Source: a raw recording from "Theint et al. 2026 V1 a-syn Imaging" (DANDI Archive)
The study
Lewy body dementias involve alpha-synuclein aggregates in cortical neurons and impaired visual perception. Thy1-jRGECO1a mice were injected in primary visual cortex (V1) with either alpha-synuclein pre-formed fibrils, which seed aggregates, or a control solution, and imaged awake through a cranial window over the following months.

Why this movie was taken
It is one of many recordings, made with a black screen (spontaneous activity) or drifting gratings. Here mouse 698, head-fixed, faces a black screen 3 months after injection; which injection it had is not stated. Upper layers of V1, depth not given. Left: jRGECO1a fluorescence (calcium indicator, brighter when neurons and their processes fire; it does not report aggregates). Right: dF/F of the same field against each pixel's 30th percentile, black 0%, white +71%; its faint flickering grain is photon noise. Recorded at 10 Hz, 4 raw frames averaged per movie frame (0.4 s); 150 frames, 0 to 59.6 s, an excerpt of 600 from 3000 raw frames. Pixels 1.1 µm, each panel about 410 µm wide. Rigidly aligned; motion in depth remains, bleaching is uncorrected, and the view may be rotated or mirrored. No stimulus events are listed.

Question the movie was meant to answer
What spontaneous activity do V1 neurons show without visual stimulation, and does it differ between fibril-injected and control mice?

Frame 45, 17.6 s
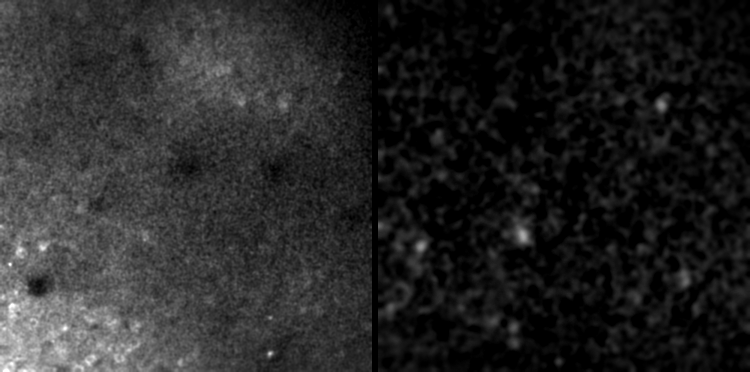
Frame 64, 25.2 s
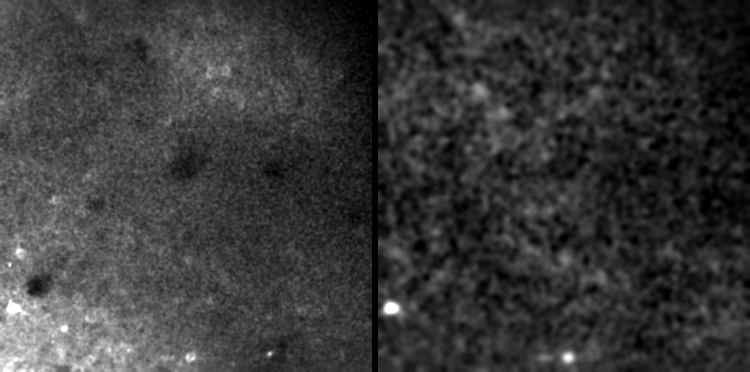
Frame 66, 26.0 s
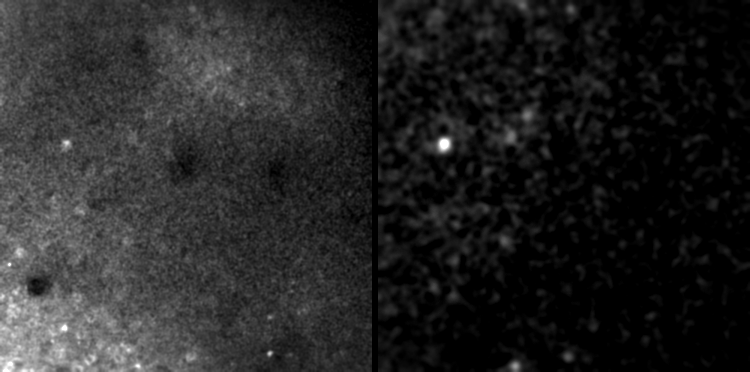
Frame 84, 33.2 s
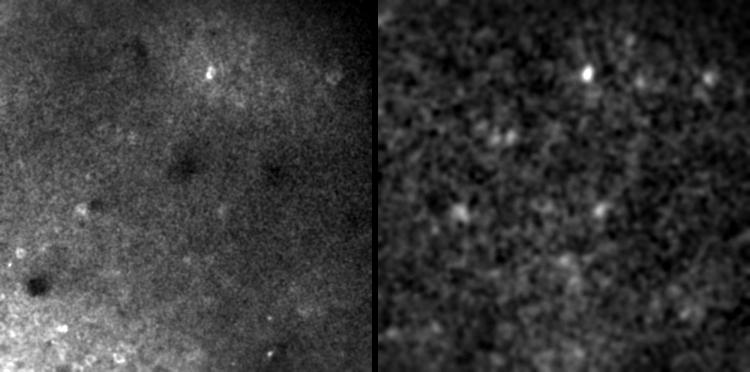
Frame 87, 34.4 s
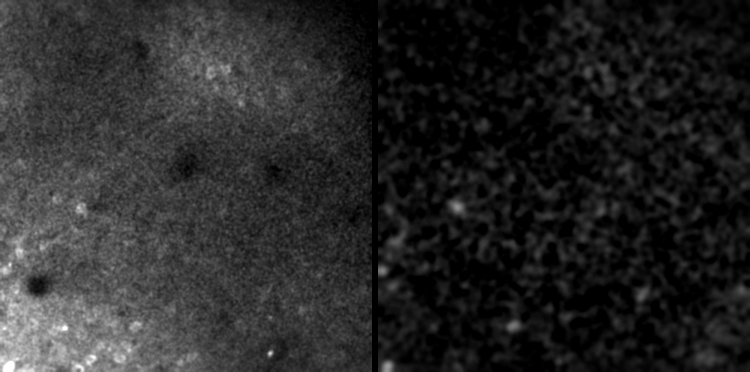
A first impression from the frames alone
The same two neurons may recur together, with the mid-field cell often leading as shared drive falls. The notes treat many of these events separately, but matching positions by eye across the sheets suggests one recurring pair. Both cells are raised at 17.6 and 18.4 s and again at 59.6 s. In three other episodes the mid-field cell comes first and the gap-side cell soon after: 36.4 then 37.2 s, 47.6 then 49.2 s, and 54.4 then 54.8 s. Several episodes fall while neuropil is low or sinking. Spontaneous activity in V1 is known to reuse ensembles, so a repeated ordered pair is plausible. Its link to the falling phase of population drive is not explained by the notes. The mid-field cell alone at 40.8 s and the gap-side cell without it at 28.8 and 30.4 s show the coupling is loose. With so few events, chance remains possible.

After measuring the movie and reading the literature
Two V1 neurons loosely coactive; order unproven
In one minute of spontaneous activity two neurons 111 micrometres apart tend to light up at about the same time, often one about a second after the other, but a search through all cell pairs would turn up dozens like this by chance, and the clip is too short to tell a loose real order from luck.

The test this finding most needs, the same pair at 10 Hz through all 3000 raw frames, could not be run: only a 60 s, 0.4 s-per-frame excerpt was available and none of the four other movies shows the field. What follows is therefore limited.

The cells are real active spots of cell size, about 10 um across and 111 um apart. Most of the reader's episodes hold: both up at 17.6-18.4 and 59.6 s, M then G at 36.4/37.2 and 54.4/54.8 s. At 47.6 s the clearest spot is a third cell and G had fired at 46.8-47.2 s; at 28.8 and 30.4 s the bright spots are others. Two M-then-G episodes, near 4 and 41 s, were missed.

Boldest claim kept: in this clip M fires before or with G in 7 of 12 G events (p 0.015 at z>3). It is not significant at z>4, and M strictly first is 5 of 12 (p 0.11; never significant in 12 definitions). For the pair alone, correlation peaks at about 0.4 with G lagging 1.2-1.6 s, p 0.007. It survives field regression and falls to 0.33 and 0.24 when one and three components of the other cells are removed, which suggests part is shared.

Counting the choice of pair weakens it: among 22,818 ordered pairs 90 are stronger, where shifted traces give about 42. Yet that is not a refutation. A simulated cell following every M bout was detected in only 34% of runs and never stood out from the field. I cannot tell a loose order from luck.

The falling-drive link is not established. M peaks fall on declining brightness in 6 of 10 (p 0.014 with one slope measure, 0.23 with another), G in 5 or 4 of 12, coupling p 0.13, and brightness at the peaks is not low. My first count had missed two G peaks on falling brightness; this one includes them.

More general and firmer: zero-lag co-activity exceeds shifted data in 5 of 5 movies, also for spots over 50 px apart and after removing field brightness and sharpness. That matches V1 ensembles already published (PMC8376248) and behaviour-linked patterns (PMC11706777). Shared drive is my inference; its cause is untested, the injection is unknown and the source paper could not be opened. Only the 1.2 s order would be new, at about 0.15.

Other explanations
1. Chance overlap of two bursty traces, selected by eye (0.3). For: about 42 shifted pairs match it; M-first p 0.08-0.73. Against: p 0.007; p 0.019 without the reader's episodes; 7 of 12 joint-or-first.
2. A real ordered pair, M about 1.2 s before G (0.15). For: one-sided lag peak in both halves; it survives field regression and, reduced, removal of other cells' components. Against: G first or with M near 46.8-47.2 and 57.2 s; asymmetric pairs not in excess in this field. Not excluded, because power is low. A monosynaptic link is far faster than 1.2 s (established knowledge).
3. Coupling tied to falling drive (included in 2, unlikely). For: M peaks p 0.014 by one slope definition; nominally larger coupling in falling phases. Against: p 0.23 by the other definition; G 5 or 4 of 12; coupling p 0.13; brightness not low (p about 0.5).
4. Neuropil, depth motion, processing (0.05). Against: regressions above, shifts at most 1 px, 111 um apart. Depth motion is only checked by sharpness.
5. Mismatched cells: true of the strongest spots at 28.8, 30.4 and 47.6 s, false for most episodes.
6. Fibril effect: untestable; injection not stated.

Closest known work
Nearest: PMC8376248 (opened passages). Same: awake mouse layer 2/3 V1, spontaneous co-activity, pairs tested against circular-shift surrogates. Differs: same-frame coactivity across sessions, no ordered pair or neuropil phase in the passages read. Left as new: only the possible 1.2 s order, unproven.
PMC11706777 (opened passages): spontaneous mouse cortex, repeatable population patterns tied to running and orofacial behaviour. Differs: tens of thousands of neurons, behaviour recorded.
PMC8643497 (opened passages): fibril-seeded mice, somatosensory cortex; pairwise correlations raised during whisking, unchanged when stationary. Differs: area, seeding site, no order.
PMC3689151 and PMC2597736 (not opened; abstract openings only): multineuron sequences in hippocampal CA3 ex vivo and in thalamocortical slices. Different preparations.

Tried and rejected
Rejected as whole explanations: wrong cells, in-plane motion and repeated frames, linear neuropil drive. Falling-phase gating: one of four peak-slope tests at z>3 reached p 0.014, the rest did not. Event order depends on threshold. Pair search in other movies failed for want of a matching field. Positive controls: a near-perfect follower was recovered at 0.95, but loose followers mostly were not, so the first control overstated sensitivity.
Processing: no projection in depth is involved; one plane. Averaging four raw frames could blur or shift order by one 0.4 s frame, not create a 1.2 s lag, but it makes same-frame order unreadable. The dF/F panel's percentile baseline and damping were avoided by using the left panel, which is 8-bit and smoothed. The 60 s excerpt of 300 s gives about 10 events per cell and could by itself yield such a pair. Spots were found automatically and not curated.

